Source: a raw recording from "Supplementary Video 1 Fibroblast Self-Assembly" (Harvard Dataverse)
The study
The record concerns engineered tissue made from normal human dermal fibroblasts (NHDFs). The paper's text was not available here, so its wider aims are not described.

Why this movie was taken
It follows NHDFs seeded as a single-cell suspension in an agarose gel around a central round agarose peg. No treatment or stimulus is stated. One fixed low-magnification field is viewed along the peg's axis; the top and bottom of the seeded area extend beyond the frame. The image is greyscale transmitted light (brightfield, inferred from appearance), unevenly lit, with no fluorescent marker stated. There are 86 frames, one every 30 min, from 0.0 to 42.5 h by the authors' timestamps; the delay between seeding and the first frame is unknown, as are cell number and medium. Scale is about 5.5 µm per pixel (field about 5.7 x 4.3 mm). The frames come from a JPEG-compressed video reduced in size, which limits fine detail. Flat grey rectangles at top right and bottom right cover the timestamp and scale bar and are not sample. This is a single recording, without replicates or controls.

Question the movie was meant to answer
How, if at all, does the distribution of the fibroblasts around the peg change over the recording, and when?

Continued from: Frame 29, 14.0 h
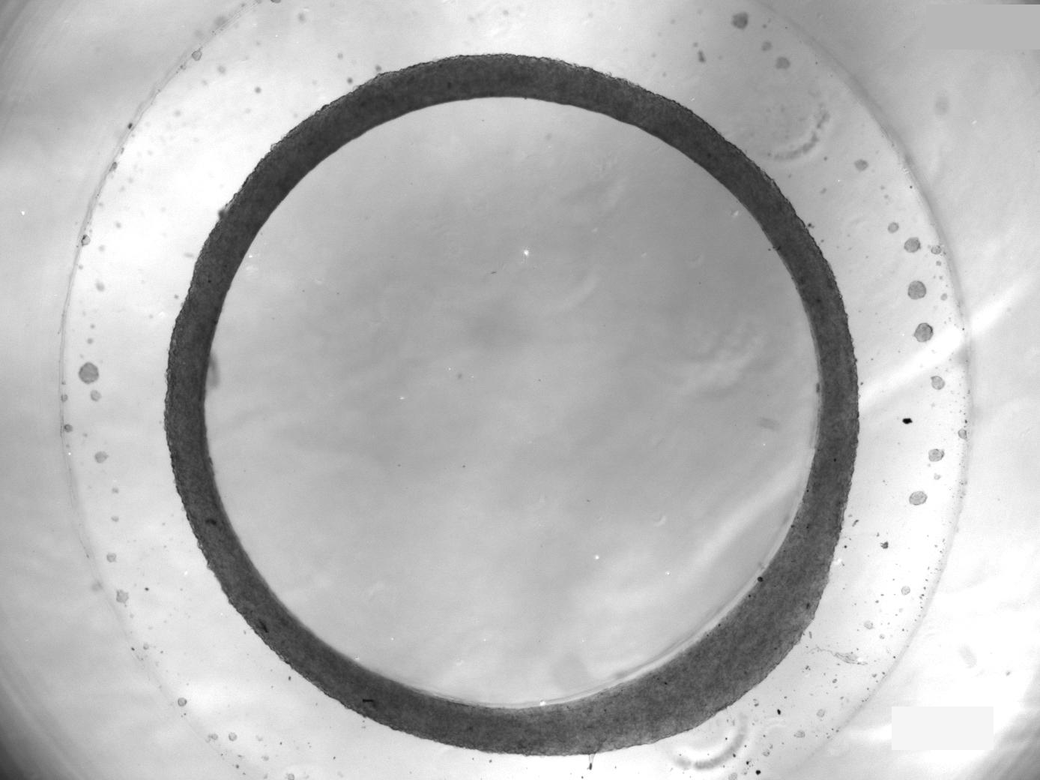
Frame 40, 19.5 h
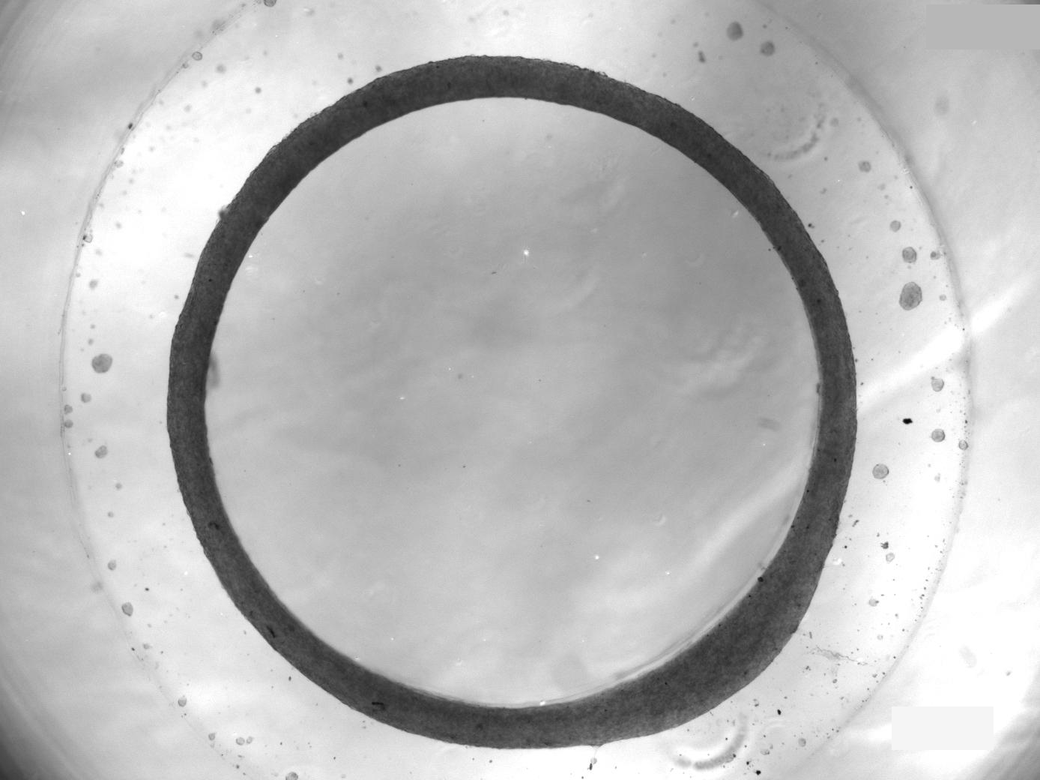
The thickest part of the fibroblast ring is now contracting along its length as well as inward, and draws in the cord on both sides. Three dark clumps in the lower-left cord slide roughly 30–50 µm along the ring toward the lower-right bulge, and the tissue of the right-hand cord shifts about 20–25 µm toward it from the opposite side. Specks fixed to the mould do not move, so this is convergent tissue movement.

The bulge's outer margin retreats another 40–50 µm, near 8 µm/h, forms a more distinct shoulder on the right, and darkens until it matches the cord. Its larger cell mass may generate more actomyosin force than the thinner cord resists. The left cord stops broadening and narrows slightly, to about 210 µm.

The tissue strand at the bottom of the ring lengthens and thins as the margin withdraws from its anchoring speck, and the shoulder begins to draw out a second point toward another, so both spots probably carry tension.

On the right, two stranded aggregates touch by about 16 h and merge into one slightly elongated body. Another moves about 240 µm, mainly toward the ring, leaving its neighbour behind, so the stranded fibroblasts remain mobile, by crawling or tethers.

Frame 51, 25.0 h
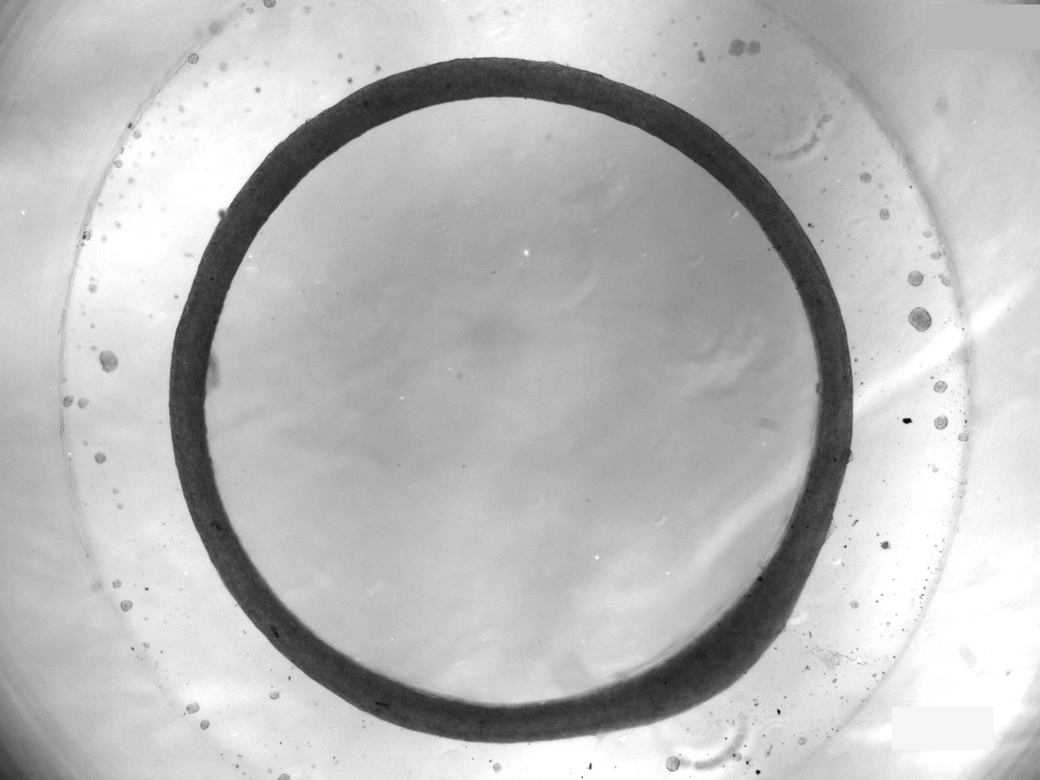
The fibroblast ring is now tightening as a single tissue, and its thick part is losing breadth fastest. The bulge's outer margin retreats about 60 µm in 5.5 h, speeding up in the last hour, while the bulge becomes slightly darker than the cord, so its cells are probably packing more densely or stacking deeper. The left cord keeps narrowing, from about 210 to 195 µm, and the ring's outer margin smooths. Sustained actomyosin tension and stronger cell cohesion could explain both.

The strand anchoring the bottom of the ring stretches, comes off its speck by about 24–24.5 h and recoils toward the margin, while the shoulder remains drawn to a point. The ring's pull is therefore now strong enough to break its few grips on the agarose. Clumps in the lower-left cord advance only about 5–20 µm toward the bulge, so movement along the ring is slower than before.

A stranded aggregate reaches the right-hand cord by about 21.5 h, then flattens into its margin as a small bump, so the ring remains adhesive and can take cells back. A tiny aggregate meets the largest one at about 21.5 h but parts from it by 22 h, so contact does not guarantee fusion; at the upper right, another pair closes steadily and touches by about 25 h.

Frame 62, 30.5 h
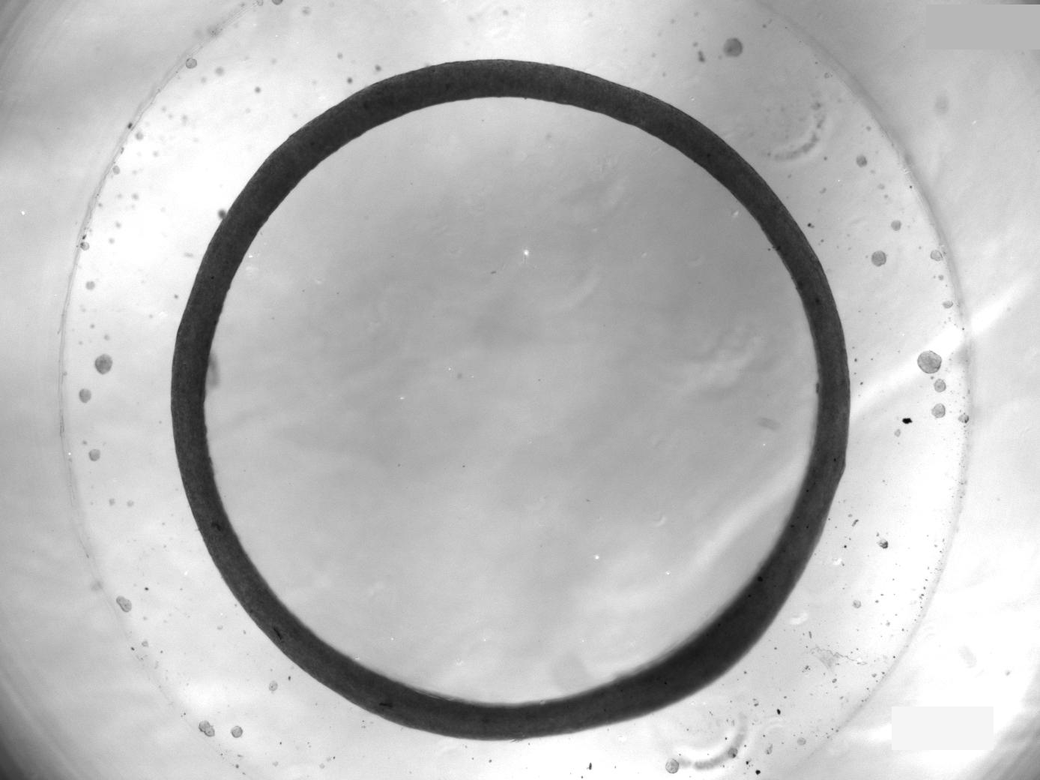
The thick part of the fibroblast ring gives way in a burst and then nearly stops. The bulge's outer margin retreats roughly 55–70 µm in this interval, almost all of it before about 27.5 h: from 24.5 to 26.5 h it runs at about 30 µm/h, some three to four times its earlier pace, and after 28 h at only 3–4 µm/h. The bulge darkens sharply over the same hours, becoming clearly the darkest part of the ring, and its inner edge shifts about 20 µm over the peg margin. Its cells are therefore probably packing tighter or stacking deeper, though cell loss could add to the narrowing.

The shoulder's pointed attachment to the agarose disappears by about 25.5 h, soon after the strand at the bottom let go. Losing these grips may have freed the rim to be pulled in by stored tension; equally, a stronger pull could have torn them off. The left cord narrows only from about 195 to 180 µm, so thick tissue had the most room to compact. Clumps in the lower-left cord creep up to about 30 µm toward the bulge. The aggregate that joined on the right sinks further in, leaving a shallow corner, probably as surface tension and cell mixing smooth the margin.

At the upper right, the touching pair of aggregates rounds into one by about 28–30 h, so fusion takes several hours. Two others on the right move more than 200 µm in opposing directions, again arguing against simple drift.

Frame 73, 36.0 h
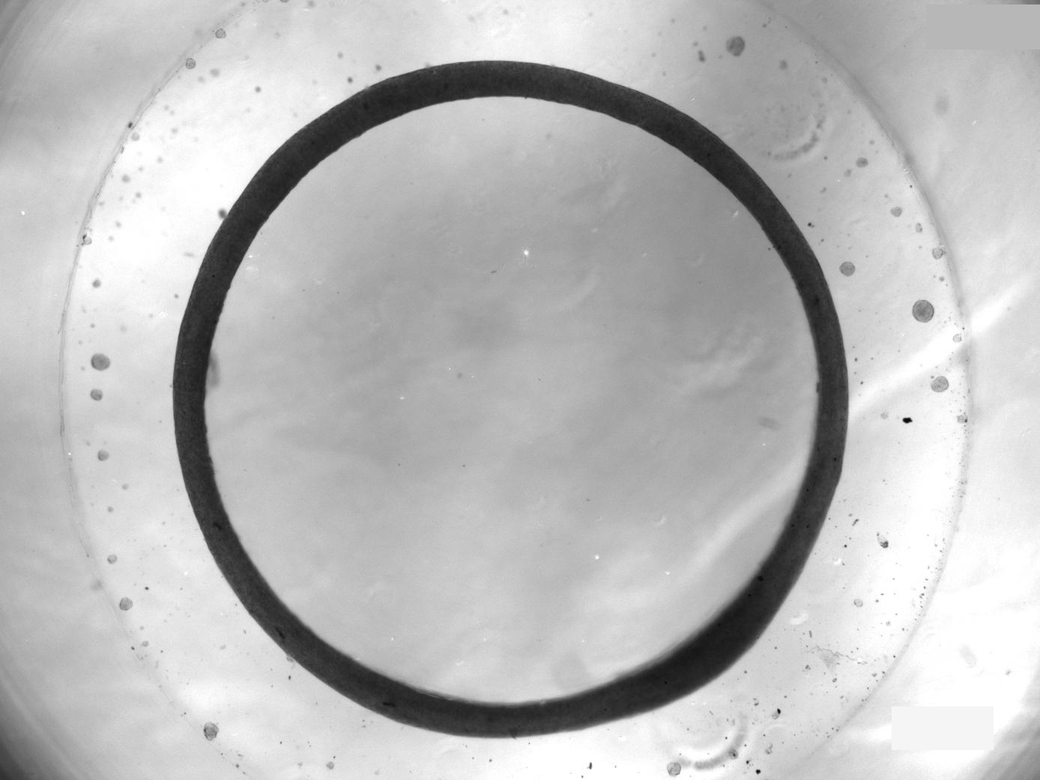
The fibroblast ring now holds a nearly steady shape, even in its thickest part. The bulge's outer margin retreats only about 5–10 µm in 5.5 h, under 2 µm/h, continuing the near-halt that followed its burst. The left cord narrows by no more than about 10 µm, to roughly 175 µm. Contractile tension is probably now nearly balanced by the peg and by resistance from packed cells and any deposited matrix; weakening contractility would look the same. The bulge stays darker and broader than the cord, at about 260 µm, so the ring has not fully evened out. Clumps in the lower-left cord shift by only about 5–20 µm, leaving little movement along the ring.

Stranded fibroblasts remain livelier. On the right, two aggregates touch by 31.5 h, form one elongated body by 32.5 h and round up over the next few hours, and lower-left aggregates also merge. Another aggregate moves about 170 µm toward the ring without reaching it, while the largest travels about 270 µm along the trough, so the ring does not simply attract them all.

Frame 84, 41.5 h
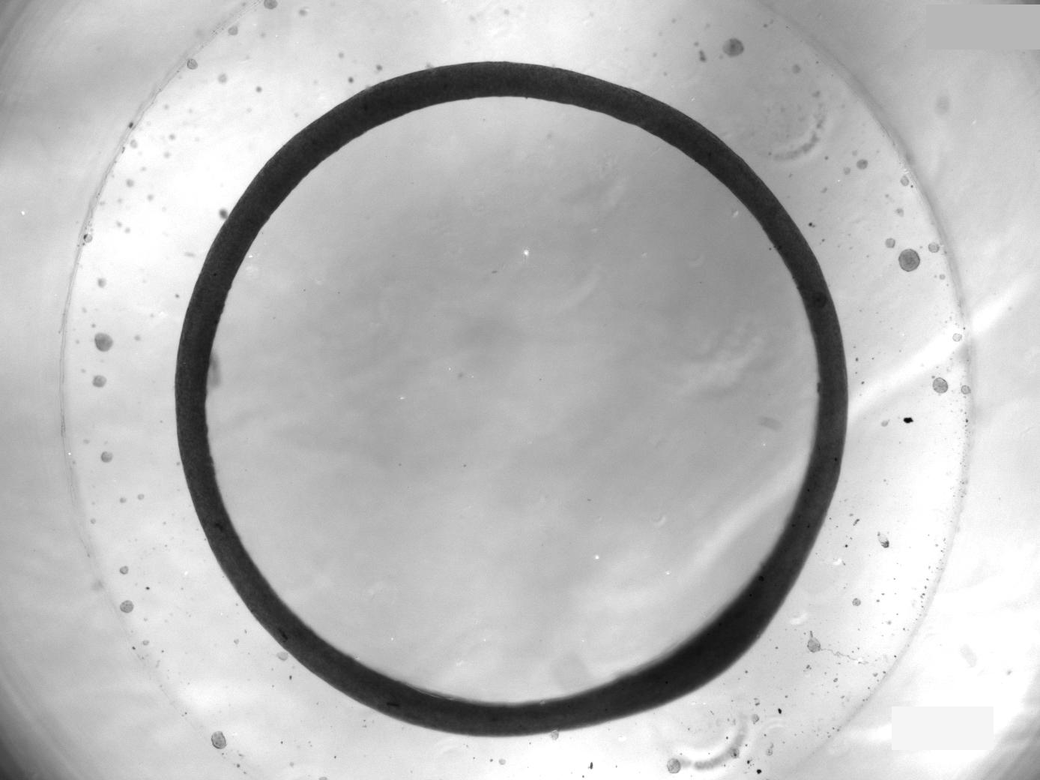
The fibroblast ring holds its steady shape but still takes in cells. Its width and outer margin change by no more than about 10 µm in 5.5 h, and the bulge stays darker and broader. Tension and resistance are probably close to balance, although waning contractility would look the same.

The aggregate that had stopped short of the right-hand cord moves diagonally inward, touches it by about 39 h, and loses its separate outline by 40.5 h, leaving a dark patch without a lasting bump on the margin. The earlier arrival remained visible at the margin for hours. Adhesion probably drew this one over or into the cord; the extra darkness suggests its cells lie above or below the tissue, not fully mixed in.

The largest aggregate travels about 280 µm further along the trough. Near the lower-right wall, the fibroblasts that had been spread along a fixed line in the mould floor let go and round up by about 38.5 h into a compact aggregate at its inner end, some 250 µm from where they first settled on it. The line was there before them, so it is not a strand they made; their flattening and net travel along it point to crawling wherever the floor offers some grip.

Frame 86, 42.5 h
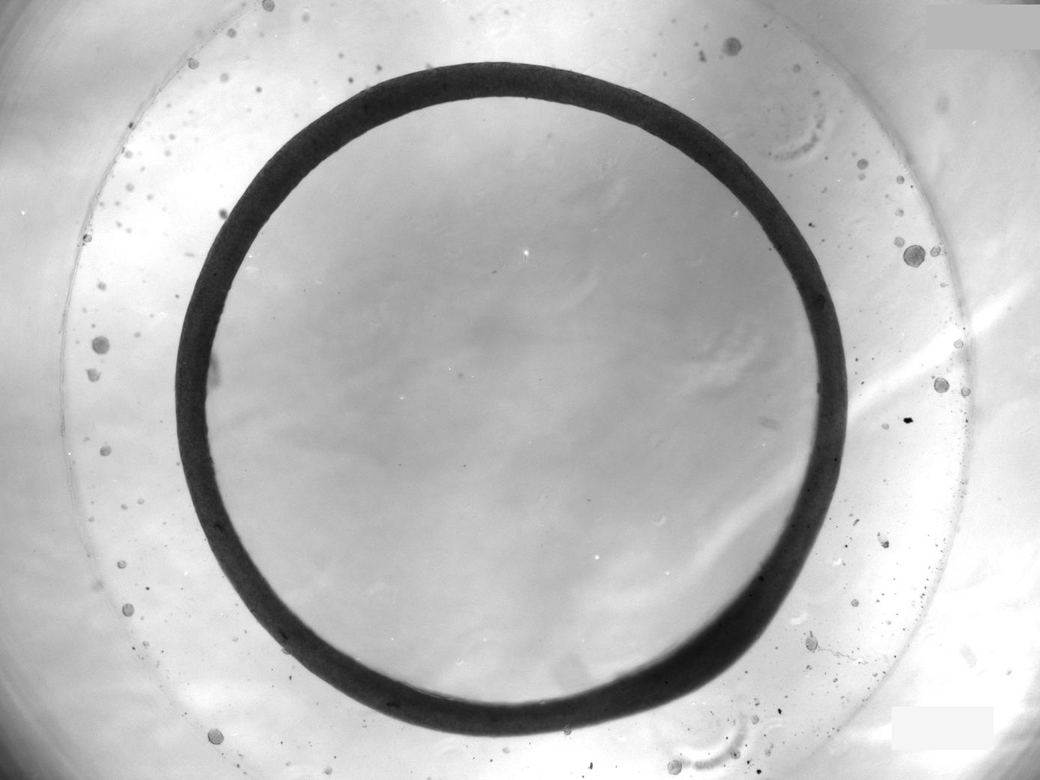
The fibroblast ring holds its shape through the last hour: neither margin moves measurably, and the bulge remains broader and darker than the cord. The redistribution is therefore front-loaded, with detachment and most folding within about 3 h, slowing closure and consolidation over roughly the next day, a last burst of narrowing in the bulge at about 24.5–27 h, and a near-plateau from about 28 h. Persistent tension against the peg probably holds it there, but a relaxed, matrix-stabilised ring would look the same; in similar dermal fibroblast rings, collagen fibrils begin to appear by day 1 (PMC8981917). Cutting the ring or inhibiting myosin would distinguish these.

The stranded fibroblasts still move. The largest aggregate shifts about 40 µm and closes on two small neighbours by roughly 25–35 µm each without fusing, while a small one beside the bottom of the ring travels about 70 µm along its margin toward the bulge. Crawling or tethers could explain this. The absorbed aggregate's dark patch persists in the right-hand cord, so its cells have not visibly blended in.

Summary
Normal human dermal fibroblasts in non-adhesive agarose bind mainly to one another, so their contractility is probably summed across cell–cell contacts. At 0 h they fill a band about 0.75 mm wide. By 0.5 h they have withdrawn from both agarose surfaces, suggesting local, roughly isotropic pulling. From 1.0–1.5 h inward movement dominates, as expected if tension acts around the ring and the peg stops it. The outer rim appears to fold over the sheet, starting at the upper left. By 2.0 h much of the ring is a dark cord about 180 µm wide. The fold runs both ways around the peg, faster on the lower left than on the right, quickest until about 3 h, and nearly stalls by 8.5 h, leaving a broad, pale lower-right stretch. That bulge then darkens and narrows at about 7–11 µm/h while tissue on both sides creeps toward it. At about 24.5–27 h it narrows in a burst of up to 30 µm/h, as strands tying the ring to the agarose let go. The ring nearly plateaus from about 28 to 42.5 h, with the bulge (about 260 µm) still thicker than the cord (about 165 µm). Stranded cells form mobile aggregates, some fusing with each other or joining the ring.

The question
The fibroblasts go from a broad, trough-filling band to a narrow, continuous-looking ring against the peg. Most redistribution comes early: detachment by 0.5 h, rapid asymmetric collapse by 2.0–2.5 h, slower closure to about 8.5 h, consolidation ending in a burst at about 24.5–27 h, then a near-plateau. The frames at 0.0, 0.5, 2.0, 8.5, 25.0, 30.5 and 42.5 h show this best. The movie answers clearly how the visible distribution changes, and when within the recording. It answers only partly overall: the top and bottom of the seeded area are initially out of view, the time since seeding is unknown, height and cell number are not measured, and one uncontrolled recording cannot establish mechanism or typical timing.

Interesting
First, compaction apparently proceeds as a fold travelling around the ring. Folded tissue may tip its neighbour over through cell–cell junctions, or uneven seeding may set the order. I am confident of the travelling front and moderately confident of folding. Fast confocal or side-view imaging of sparsely labelled cells, with seeding density varied, would test this.

Second, tissue converges on the bulge from both sides, beginning at about 11 h and fastest at 14–19.5 h, while specks on the mould stay still. The thicker tissue may pull harder than the cord. Its late burst coincides with the loss of two attachments to the agarose, at about 24–25.5 h. I am confident of the movement and the timing, less of the causes: release could trigger the burst or result from it. Nuclear tracking, cutting the strands early and local myosin inhibition would test this.

Third, stranded aggregates move up to about 280 µm in 5.5 h, in differing directions, and two join the right-hand cord. I am confident that they move, but not how. One at the lower right flattens on a fixed line in the mould floor, ends up some 250 µm along it and rounds up again, which favours crawling where there is grip. Fibronectin and actin imaging and tracer beads would separate crawling, tethers and local flow.

